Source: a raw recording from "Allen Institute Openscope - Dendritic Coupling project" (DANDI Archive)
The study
Awake, head-fixed mice, free to run on a wheel, watch Gabor-patch sequences or natural movies that become familiar and are violated in later sessions. Two depths of visual cortex are imaged at once to ask whether coupling between apical dendrites and somata depends on how well visual input matches predictions.

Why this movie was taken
It is one recording of many, not chosen for its content. Female mouse 621603 (Rbp4-Cre;Camk2a-tTA;Ai93, 172 days), anteromedial visual area, two-photon GCaMP6f in layer 5 pyramidal neurons (brighter when calcium rises). Left: nominal depth 20 µm, aimed at apical dendrites. Right: 310 µm, aimed at cell bodies. A bright cell may ghost at the same spot in the other panel. Four 0.3 s Gabor images then 0.3 s blank repeat every 1.5 s throughout; violating sequences at 7.8-12.0 and 28.8-34.5 s. Running is mostly near zero, with bouts at about 13-20 s (2.2 s means up to 19 cm/s), 27-33 s (up to 8) and 38-42 s (up to 3). 160 frames over 44.41 s, about 0.28 s apart, each averaging 3 raw frames (10.7 Hz), motion-corrected and denoised by the authors. Contrast fixed separately per panel, gamma 0.7; scale not recorded.

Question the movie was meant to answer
How does calcium activity in each plane vary over time, and does it relate to the other plane, regular or violating sequences, or running?

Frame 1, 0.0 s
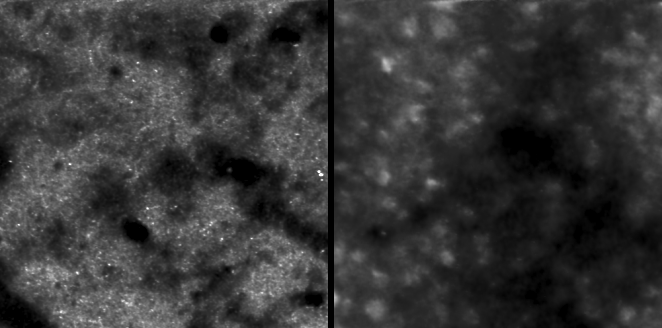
Layer 5 pyramidal neurons span the cortical depth, so this recording catches two ends of the same cell class. Their apical tufts branch near the brain surface, where other work shows that long-range feedback arrives, while their somata below integrate this with basal, largely feedforward input and fire. Spikes can back-propagate into the tuft, and dendritic calcium spikes can drive somatic bursts. GCaMP6f reports the resulting calcium, rising fast but decaying over hundreds of milliseconds, so separate spikes blur together. The experiment asks whether the link between the compartments changes when familiar Gabor sequences are violated, with running as a competing influence through arousal.

In the superficial plane, fine tuft processes form a dense, speckled neuropil, its bright points probably dendrites cut in cross-section. Unlabelled round holes and a diagonal dark band are probably blood vessels. In the deeper plane, soft rounded patches are probably somata, mixed with out-of-focus neuropil; the dark central zone may be the shadow of overlying vessels rather than silent tissue.

The mouse is near rest and viewing a regular sequence. No soma or dendritic branch stands out as strongly active, though a few cells and puncta are brighter. One frame cannot separate their activity from higher indicator expression, so this is only a reference.

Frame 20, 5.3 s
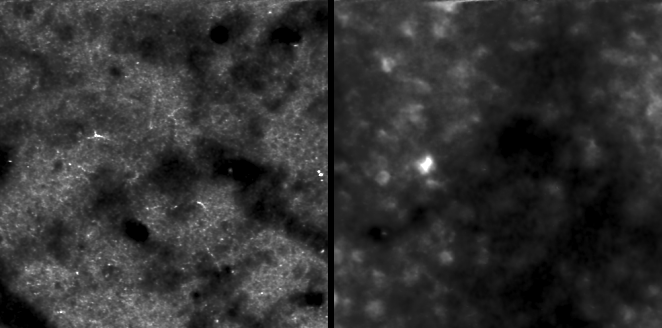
Single layer 5 neurons take turns firing while the mouse rests and the sequence stays regular, so neither violation nor running is needed for these transients. Different somata brighten and fade within about a second, suggesting brief spike bursts rather than a population-wide response. The first strong burst peaks at 1.1-1.4 s in a soma near one corner, while a short beaded tuft process far across the field brightens with it. One soma beside the dark zone rises at 2.8 s, fades, and rises again at 4.5 s; a hooked tuft branch laterally close to it brightens both times. That repeated pairing fits one neuron's soma and tuft active together, but without tracing the trunk it remains a guess.

Another soma fires at 3.4 s with no clear tuft response, then fires harder at 5.3 s and becomes by far the brightest cell. Only with this larger burst do several tuft segments light up along their length, including a forked branch close to above it. A weak burst that fails to invade the tuft would explain the difference: in mouse V1 about 40% of layer 5 somatic events, mostly small ones, are lost on the way to the tuft (PMC6974354). The frame rate cannot tell which compartment led. Most neuropil stays steady, and locking to particular Gabor images cannot be judged yet.

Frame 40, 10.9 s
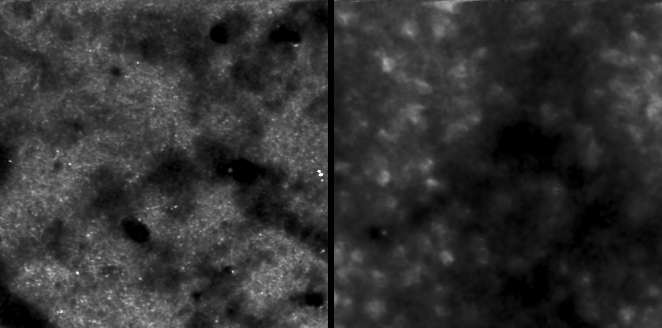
The layer 5 neurons keep firing in turn, and the violating sequences that start at 7.8 s draw no obvious population surge. The soma that dominated at 5.3 s has partly faded by 6.1 s, then fires a second strong burst at 6.4-7.0 s, still during regular images. The same forked tuft branch above it fades and relights with it, peaking at 6.4 s, which strengthens that pairing. The corner soma that fired at 1.1 s is bright again at 7.3 s, before the violation, so its onset cannot be a response to it. The same beaded tuft chain that accompanied its first burst lights up too; it lies far to one side, so either one wide tuft or shared input to separate cells could link them.

Just after the violation begins, a few tuft branches flash at 8.1-8.4 s as a diffuse deep cluster at the field's edge brightens modestly. Two somata flanking the dark zone then peak at 8.9 s, one already rising at 8.1 s, and are dim by 10.1 s. The other is the cell that fired at 2.8 and 4.5 s, and its hooked tuft branch returns with it. These could be violation responses, but similar transients occurred during regular images. By 10.3-10.9 s both planes are mostly quiet although the violation continues, arguing against a sustained, widespread error signal here.

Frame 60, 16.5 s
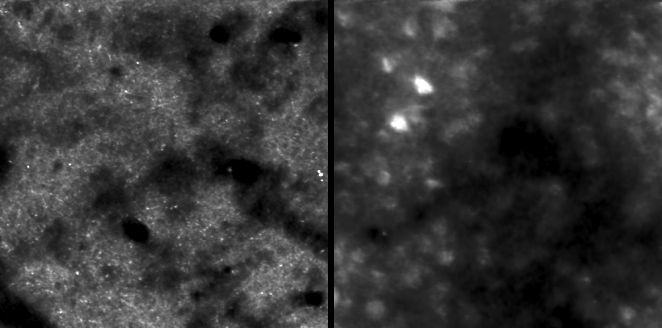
Layer 5 neurons stay quiet through the last of the violation and just after it, then several fire strongly about when running begins. No soma stands out from 10.9 to 12.8 s, while one thin tuft process lights up at 11.5-11.7 s. Two widely separated somata start to rise at 13.1 s and are bright at 13.4-13.7 s; one is the corner cell that fired at 1.1 and 7.5 s, and its distant beaded tuft chain lights up for the third time. The soma that dominated at 5.3 s then fires at 14.0 s as strongly as before, and its forked tuft branch and companion segments return with it. Repetition of the same branches with the same soma makes this one of the best-supported soma-tuft pairings so far, though the trunk is unseen.

Another soma beside the dark zone fires modestly at 15.4 s with no tuft response. By 16.5 s two neighbouring somata, dim at 15.6 s, have become the brightest cells, with several short tuft segments in roughly the region above them.

The timing fits arousal raising excitability, as running does in many visual cortical neurons, but running speed is known only as 2.2 s averages, the regular sequence also returned at 12.0 s, and similar bursts occurred at rest. Neither plane brightens as a whole.

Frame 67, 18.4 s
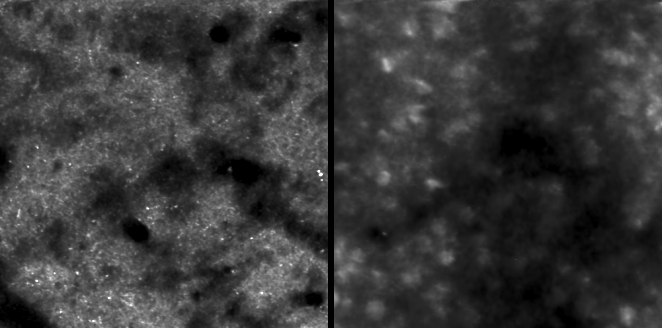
The layer 5 tuft now produces its clearest multi-branch event so far, while the bright somatic pair decays to near its earlier level by about 17.3 s, as expected after a short burst. At 17.0 s a few thin tuft processes at the far edge of the field light up. At 17.3 s several separated segments, one long and continuous, brighten together, and most have faded by 17.9 s. Such simultaneous calcium along branches fits a regenerative or back-propagating event in one branching tuft, or co-active tufts of several cells.

These are largely the segments that flashed together at 8.1-8.4 s, and the same diffuse deep cluster at the field's edge, probably overlapping somata and dendrites, brightens with them again. The repetition points to that cluster as their likely source. One soma almost directly beneath the long segment also rises at 17.0-17.3 s, but it stayed dark during the earlier flash, so it is a weaker candidate. A soma cut off by another edge fires at 17.6-18.2 s without an obvious tuft response, but its tuft may lie outside the field.

By 18.4 s both planes are quiet although the running bout continues, so running does not keep these cells firing steadily.

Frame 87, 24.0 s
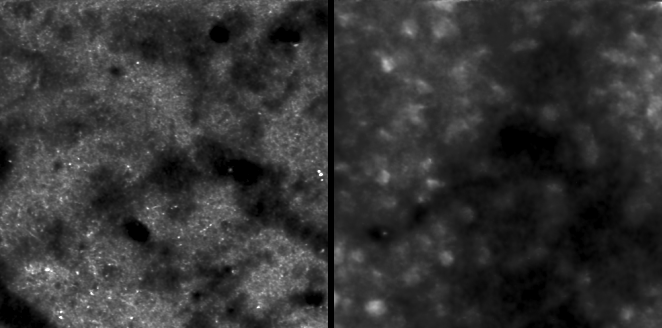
The layer 5 tuft first repeats part of its earlier event, then one neuron fires its strongest burst since running ended at about 20 s. At 18.7-19.0 s the segments that lit at 17.3 s brighten again, with extra branches elsewhere, and the diffuse deep cluster at the field's edge rises with them, so the same small group of cells has probably been recruited again.

The corner soma that fired at 1.1, 7.5 and 13.4 s, dim at 21.2 s, is bright from 22.1 to 23.2 s and fading by 24.0 s, during a regular sequence at rest, so neither current running nor violation is needed. At 22.1 s several tuft segments light up around the position above it, but most are the cluster's familiar ones, and the cluster brightens too. They fired at 17.3 and 18.7 s when this soma was silent and were absent from its earlier bursts, so they more probably belong to the cluster; their fading well before the soma therefore says little about clearance within one cell. The soma's more reliable companion is the distant beaded tuft chain, which lights up at 22.3-22.6 s, as in all three earlier bursts.

Coupling looks incomplete elsewhere: a soma at the far edge flashes at 21.2 s without an obvious tuft response.

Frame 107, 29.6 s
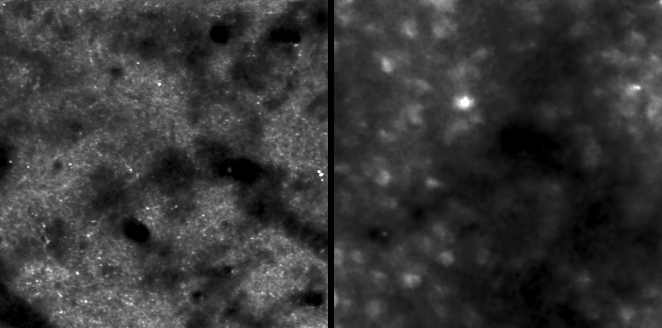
Layer 5 neurons keep firing in brief turns from rest, through running onset at about 27 s, and into the second violation at 28.8 s, with no population surge. At 24.6 s the soma paired with the forked branch fires a smaller burst and the fork stays dark. At 24.9 s another soma and thin tuft segments almost directly above it brighten together, as the edge cluster and its segments flash again. The soma flashing at the field's edge at 26.0 s has no clear tuft partner.

Two neighbouring somata then fire in turn: one at 27.1 s with a tuft segment near it, the other, beside the dark zone, at 27.7 s with a faint distant tuft fork. At 28.2 s a soma elsewhere produces one of the strongest bursts so far, with several tuft segments close above it and to one side; it starts at 27.9 s, so the violation cannot have caused it.

After the violation starts, a new set of branched tuft segments lights up at 29.1-29.3 s with no newly bright soma beneath, and is fading by 29.6 s. The soma that fired first at 27.1 s is now the brightest cell again. Its nearby tuft segment responds only about a quarter as strongly as before although the soma is at least as bright, so how far a burst invades the tuft probably varies from one burst to the next.

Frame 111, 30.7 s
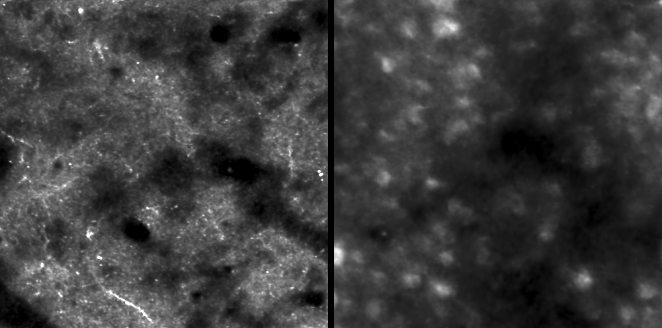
Layer 5 activity switches from one dominant cell to several cells firing within about 0.3 s, the broadest co-activation so far. The strongly firing soma decays sharply by 29.9 s and is near its earlier level by 30.2 s, as a short burst should. At 30.7 s somata scattered across the field brighten together, including one at the edge, while several separate tuft processes light up, one a long continuous branch.

One newly active soma lies almost beneath the upper end of that branch, but is only moderately bright; the thin shape argues against ghosting, though no trunk is visible. The strongest soma, at the field's edge, has no clear tuft partner. A short segment beside a vessel is active earlier, at 30.2-30.4 s, so the tuft events are not all synchronous.

Shared input probably recruits these cells: perhaps the second violating sequence, which began about 0.4 s earlier, or running-related arousal. A single surge well into the violation cannot separate these from chance overlap.

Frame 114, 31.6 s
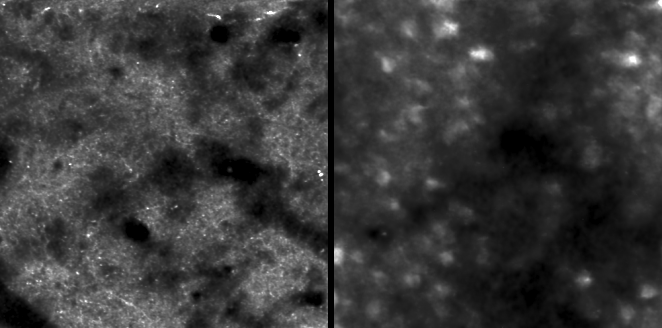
The surge continues as a staggered relay, with layer 5 neurons firing one after another rather than all together. At 31.0 s a soma already slightly bright at 30.7 s becomes one of the brightest, and another far across the field switches on; a third joins at 31.3 s, as the first wave fades. Shared drive from violation or running could still recruit them, but their spread across several images argues against one time-locked error signal.

In the tuft, the long branch remains active at 31.0 s, is faint by 31.3 s and has gone by 31.6 s. The soma almost beneath its upper end dims over the same period, modestly strengthening that pairing.

At 31.6 s elongated tuft segments light up along one edge of the field, just as a soma at the nearest corner becomes bright. Timing makes that cell a possible partner for the closest segment; the nearby bright soma is already past its peak. The trunk remains unseen, and the other segments may belong to different cells.

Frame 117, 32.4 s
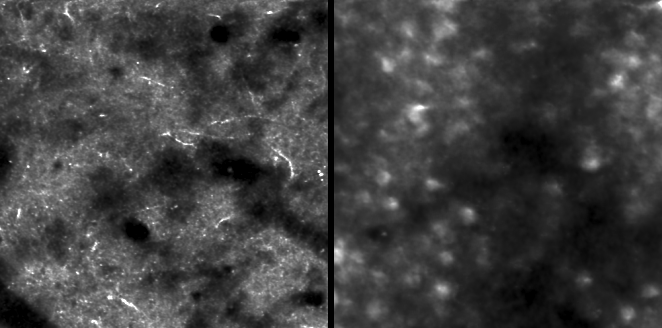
Layer 5 neurons go from single-cell firing to another broad surge, now with the most extensive tuft activation so far. One soma flashes at 31.8 s and decays over the next two frames; several short tuft segments at some distance from it rise and fall with it, so its burst is not isolated from the tuft, although shared input to other cells could look the same. By 32.4 s several scattered somata brighten moderately, while many separate tuft branches, some long and continuous, light up across the field. Vessels and neuropil texture hardly change, so a focus shift is unlikely. Regenerative or back-propagating events in several cells probably coincide, or a few wide tufts cross the plane repeatedly.

A curved branch lies near one newly active soma beside the dark zone, a plausible pair with no visible trunk. Most other branches lack an obvious soma below. The edge segments that lit with the corner soma at 31.6 s are already fading.

This surge comes about 0.6 s into a violating sequence. In a closely related version of this stimulus only the fourth image, 0.9 s in, breaks the pattern (PMC10860604); if that holds here, the surge precedes that image and follows the previous one by more than a second, which fits an immediate error signal poorly. No comparable surge followed the first violation, and running has by now slowed to about 1 cm/s on average.

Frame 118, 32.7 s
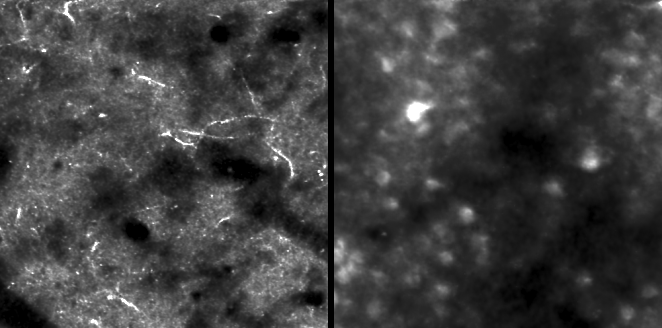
The layer 5 surge holds across both planes, while within the somatic plane it narrows toward one dominant burst. One soma, only moderately bright at 32.4 s, is now by far the brightest cell, suggesting a rapid run of spikes; several scattered somata dim, while the cell beside the dark zone strengthens. Averaged over the field, calcium in both planes stays near its peak, so at population level they rise together even though individual cells differ in timing.

In the tuft, the long crossing branches and the curved branch remain lit, and more of their length becomes visible. Forked segments along one edge, new at 32.4 s, also strengthen; the neighbouring edge segments that fired at 31.6 s with the corner soma do not recover, so a different cell is probably responsible. A short segment to one side of the dominant soma also strengthens, making a possible pair, though no trunk links them.

The widespread tuft signal precedes this soma's peak, as dendritic spikes promoting a burst would predict. However, the soma was already active at 32.4 s, and layer 5 calcium signals rise and decay more slowly in the soma than in its dendrites (PMC6974354), so the order of spiking remains unresolved. The violation continues and the running bout is slowing, so neither can be singled out.

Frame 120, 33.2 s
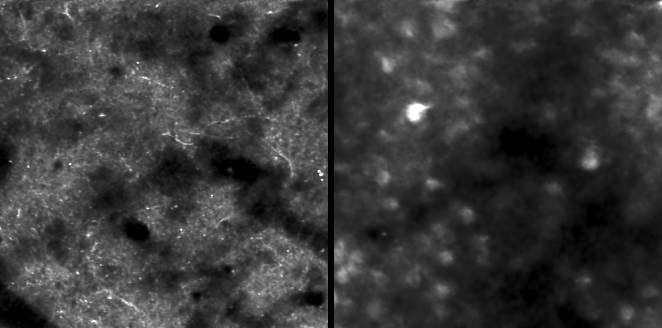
The widespread tuft event now collapses while the dominant layer 5 soma stays bright, the clearest difference so far in how long calcium lasts in individual elements of the two planes. The curved branch dims by about a third by 33.0 s while the long crossing branches and the forked edge segments still hold near their peak; by 33.2 s all have dropped, to roughly a quarter to a half of their peak. Their nearly joint decay fits one shared episode ending, in a few wide tufts or several co-active ones. Vessels and a stable cluster of bright puncta look unchanged, so a focus shift is unlikely to explain it.

Calcium signals are known to decay more slowly in layer 5 somata than in their dendrites (PMC6974354), but the soma may also have kept spiking without invading the tuft, and it need not own any of these branches. Its saturated display could hide an early decay. The soma beside the dark zone falls to about 60% of its peak and several weaker cells fade, so most of the somatic plane quietens together with the tuft.

The violating sequence continues as the tuft quietens, arguing against sustained violation-driven tuft activity; running is ending about now, so waning arousal could contribute.

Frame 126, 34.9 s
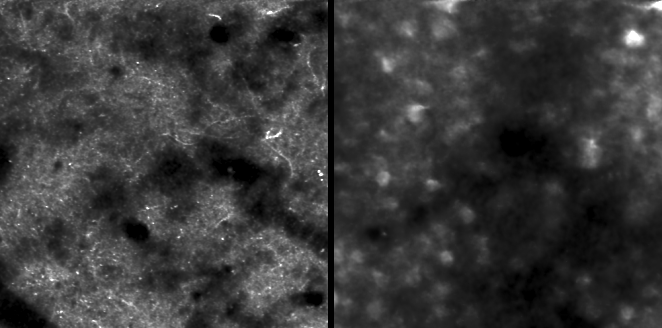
After the big surge the layer 5 network goes quiet for about a second, then restarts after running has ended. From 33.2 to 34.1 s the dominant soma fades steadily and no new tuft branches light up, so its burst was ending. Going by the 1.5 s cadence, another violating sequence began near 33.3 s without an early surge, which weakens the idea that the earlier surges were locked to violation.

The edge segments that fired with the corner soma at 31.6 s brighten again at 34.4-34.9 s, and that same soma, cut off at the very corner of the field, rises with them. This second joint event strengthens their pairing. A second soma close by climbs only from 34.6 s and is brightest at 34.9 s; because it was silent at 31.6 s, its later rise is not good evidence that these dendrites drove it.

At 34.9 s a hooked tuft branch switches on as a soma beside the dark zone rises, next to the one that fired at 32.4-33.2 s. This is the hook and the soma that brightened together at 2.8, 4.5 and 8.9 s, so two adjacent cells can now be told apart there, and this pairing is the most often repeated so far. The hook is laterally offset, arguing against ghosting. Violation ended at 34.5 s, so neither it nor running is needed to sustain this activity.

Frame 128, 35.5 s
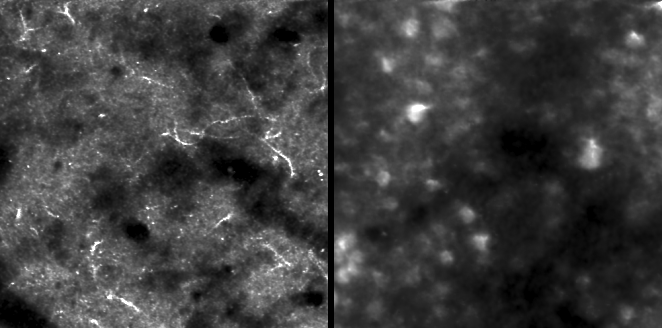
Layer 5 neurons launch another broad tuft event, comparable to that at 32.4 s, but now at rest and after violation has ended, so neither current running nor ongoing violation is required. By cadence, a regular sequence began near 34.8 s. The surge therefore comes about 0.7 s into it, close to the 32.4 s timing, so sequence-locked input, a response to the switch back, or chance all remain possible.

At 35.2 s the tuft segments that fired at 17.3, 18.7 and 22.1 s switch on near one edge as the same diffuse deep cluster begins to rise; both strengthen by 35.5 s, so this group has been recruited together again. Beside the dark zone the two adjacent somata fire in turn: the one with the hooked branch peaks at 35.2 s, hook included, and its neighbour climbs by 35.5 s as the curved branch lights up, repeating the pairing of 32.4-32.7 s. The long crossing branches and the forked edge segments also return, and about 65% of the tuft area active around 32.7 s takes part again, which suggests a recurring set of cells rather than a random mix. The trunks are still unseen.

Two other somata brighten at 35.5 s without clear tuft partners, while the second corner cell decays, so coupling remains uneven across cells.

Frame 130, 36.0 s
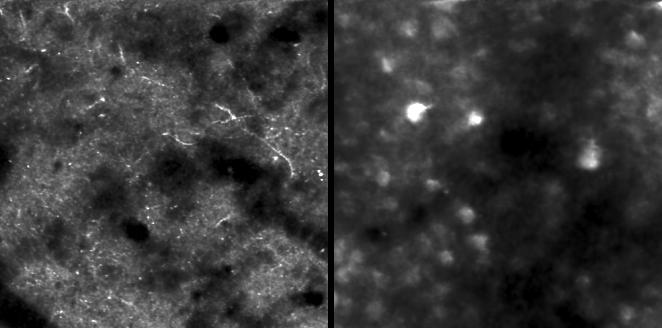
The broad tuft event breaks up while the strongest layer 5 somatic firing concentrates into two cells. Averaged over the field, both planes peak at 35.5-35.8 s and fall together by 36.0 s, so they do not diverge as populations; only single cells outlast the rest. One soma, already active at 35.5 s, brightens further by 35.8 s and stays bright, suggesting a rapid run of spikes; the short process leaving it is probably a proximal dendrite. A second soma nearby is barely raised at 35.8 s and strongly active at 36.0 s.

The tuft segments near one edge and the diffuse deep cluster fade together, as expected if they belong to the same cells. The crossing branches last longer but are much fainter by 36.0 s. The curved branch falls to less than half, while the soma paired with it is only beginning to decline.

At 36.0 s a forked tuft branch lights up far to one side, and a short beaded process brightens close above the dominant soma. The same two places glowed faintly at 27.4-27.7 s, when the second soma last fired strongly, and it fires now, so both are better matched to that cell than to the dominant one. With the mouse at rest on a regular sequence, such events need neither ongoing violation nor running.

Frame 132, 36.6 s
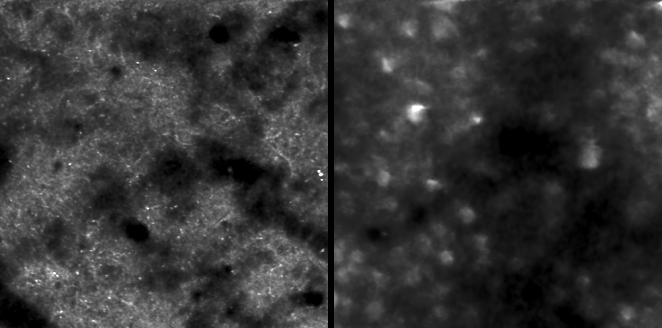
The layer 5 network is now mostly shutting down and clearing calcium, with no new cell or tuft branch clearly switching on. In the tuft, the crossing and curved branches fade first and are near their resting level by 36.3 s. The forked branch still holds about two thirds of its peak at 36.3 s and the beaded process above the dominant soma has not dimmed at all; both are almost lost in the neuropil by 36.6 s. The second soma follows nearly the same course, still strong at 36.3 s and down to about a third by 36.6 s, which supports its match with those two processes.

The dominant soma remains the brightest cell but is declining slowly. It may have fired more spikes or built up a larger calcium load than the second soma, whose burst was probably shorter. The soma paired with the curved branch also fades more gradually than that branch. As at 33.2 s, tuft signals tend to end first, which fits slower decay in the soma or late somatic spikes that fail to invade the tuft; the near-matching decay of the second soma and its fork shows that the gap is not the same in every cell.

By cadence, a new regular sequence began near 36.3 s, too recently to test whether surges follow about 0.6-0.7 s after sequence onset.

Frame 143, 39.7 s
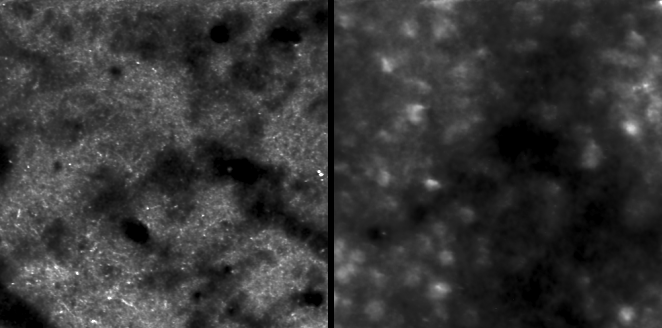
Layer 5 neurons produce another scattered tuft event, then a smaller one that helps separate two cells' likely branches. At 37.1 s, before running resumes, several distant tuft segments light up as two somata burst. Beside the dark zone the soma with the hooked branch fires too, and its hook lights up once more, the fifth time they have been active together. Most segments are faint by 37.7 s. One soma flanked by two of them stays bright until about 38.0 s and declines through 39.7 s, again outlasting its possible tuft partners.

The second soma, near the field's corner, is dim at 37.7 s but bursts again at 38.5 s. Two segments seen at 37.1 s also return, one roughly above it, while those flanking the first soma do not. This selective repetition strengthens the corner soma's pairing, although the trunks are unseen.

By cadence, both events fall about 0.7-0.8 s into regular sequences, hinting at stimulus locking, but many sequences drew no surge. After slow running begins at 38 s, other somata brighten by 39.7 s without a tuft-wide event, so running alone does not recruit the tufts here.

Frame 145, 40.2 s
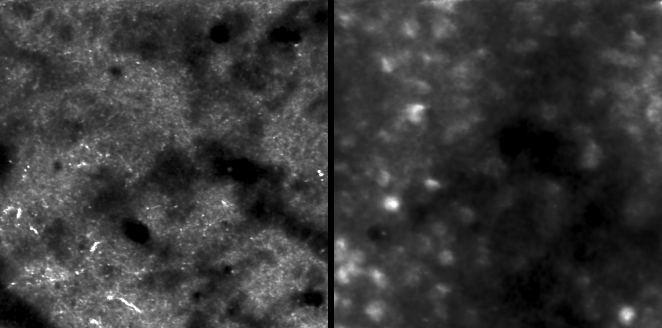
Layer 5 neurons launch another regional tuft event, now during slow running and a regular sequence. A long branch, faintly active at 39.7 s, brightens by 39.9 s with several separate segments toward one edge, while the diffuse deep cluster below that edge rises. These are again the segments that fired with the cluster at 17.3, 18.7, 22.1 and 35.5 s, so they probably belong to its cells. By 40.2 s a new patch of short processes has joined them. Most other neuropil stays steady, so this is probably regenerative or back-propagating calcium in a few neighbouring tufts.

One soma near several of these segments is weakly active at 39.9 s and by far the brightest in its neighbourhood at 40.2 s, suggesting a rapid burst. It is the cell that flashed at 31.8 s, and the same short tuft processes accompanied it then, which separates its likely branches from the cluster's. They peak with the soma or a frame later, so for this cell the tuft does not lead.

The soma near another corner fires a third time at 39.9 s, nearly as brightly as at 37.1 and 38.5 s, but its tuft segments stay dark, so the same cell can burst with or without visible tuft calcium.

By cadence, this falls about 0.6-0.9 s into a sequence, a weak hint of stimulus locking.

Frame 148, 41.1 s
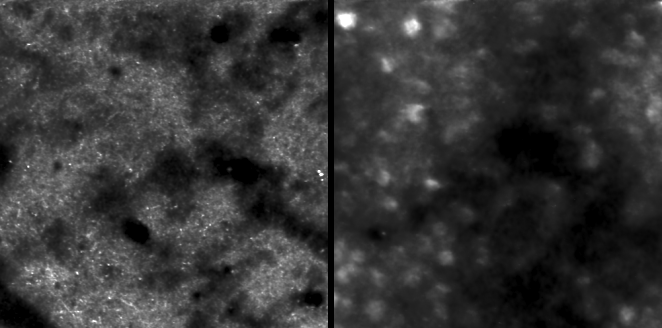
The layer 5 network clears the regional tuft event while firing passes to a different pair of cells. The tuft segments dim by 40.5 s and are almost lost by 40.8 s, and the diffuse deep cluster fades with them. This time the soma amid these branches does not clearly outlast them: it is already dimming at 40.5 s and close to its earlier level by 41.1 s. So slower somatic clearance alone cannot explain the long somatic signals seen before; those bursts probably went on longer.

Two neighbouring somata near one corner, dim at 40.5 s, are strongly active by 40.8 s and still bright at 41.1 s. Only a thin tuft process in roughly that region brightens at 40.5-40.8 s, a tentative partner for one of them, with no visible trunk. By cadence, they switch on around the blank or the next sequence's start, probably too early to be a response to its first image and outside the suggested 0.6-0.9 s window. Slow running continues, so arousal remains possible.

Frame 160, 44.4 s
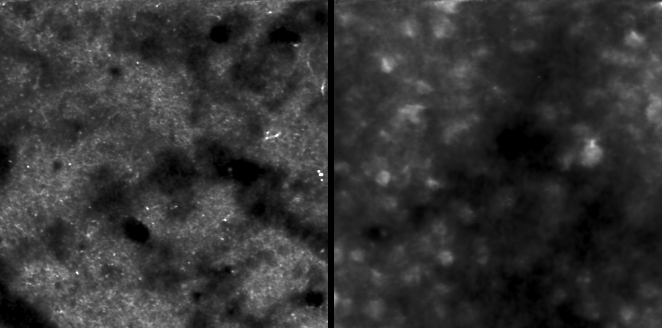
Layer 5 neurons clear much of the corner pair's burst by 41.6 s, then pass firing on through another tuft event. At 41.6 s an edge soma flashes and a soma next to the one that dominated at 32.7-36.0 s, or another part of that cell, fires strongly; it fires again, brighter, at 42.7-43.3 s and is the brightest cell in the field. At 42.2 s, as running ends, scattered tuft branches light up, among them a forked branch that follows a soma beside the dark zone as it rises and peaks at 42.5 s. A thin tuft branch then extends to almost directly above this soma, a plausible pair with no visible trunk. By cadence, this tuft event falls near a sequence boundary, outside the 0.6-0.9 s window, which weakens the case for stimulus locking.

Both planes are mostly quiet by 43.9 s. At 44.1-44.4 s, at rest and 0.3-0.6 s into a regular sequence, the neighbouring round soma brightens and a hooked tuft branch lights up close above it. This is the pair seen at 2.8, 4.5, 8.9, 34.9 and 37.1 s, now for the sixth time, at rest or nearly so each time, and including one violation. That makes it the best-supported soma-tuft pairing here. Overall, coupling appears selective and repeatable for some cells, without clear dependence on violation or running.

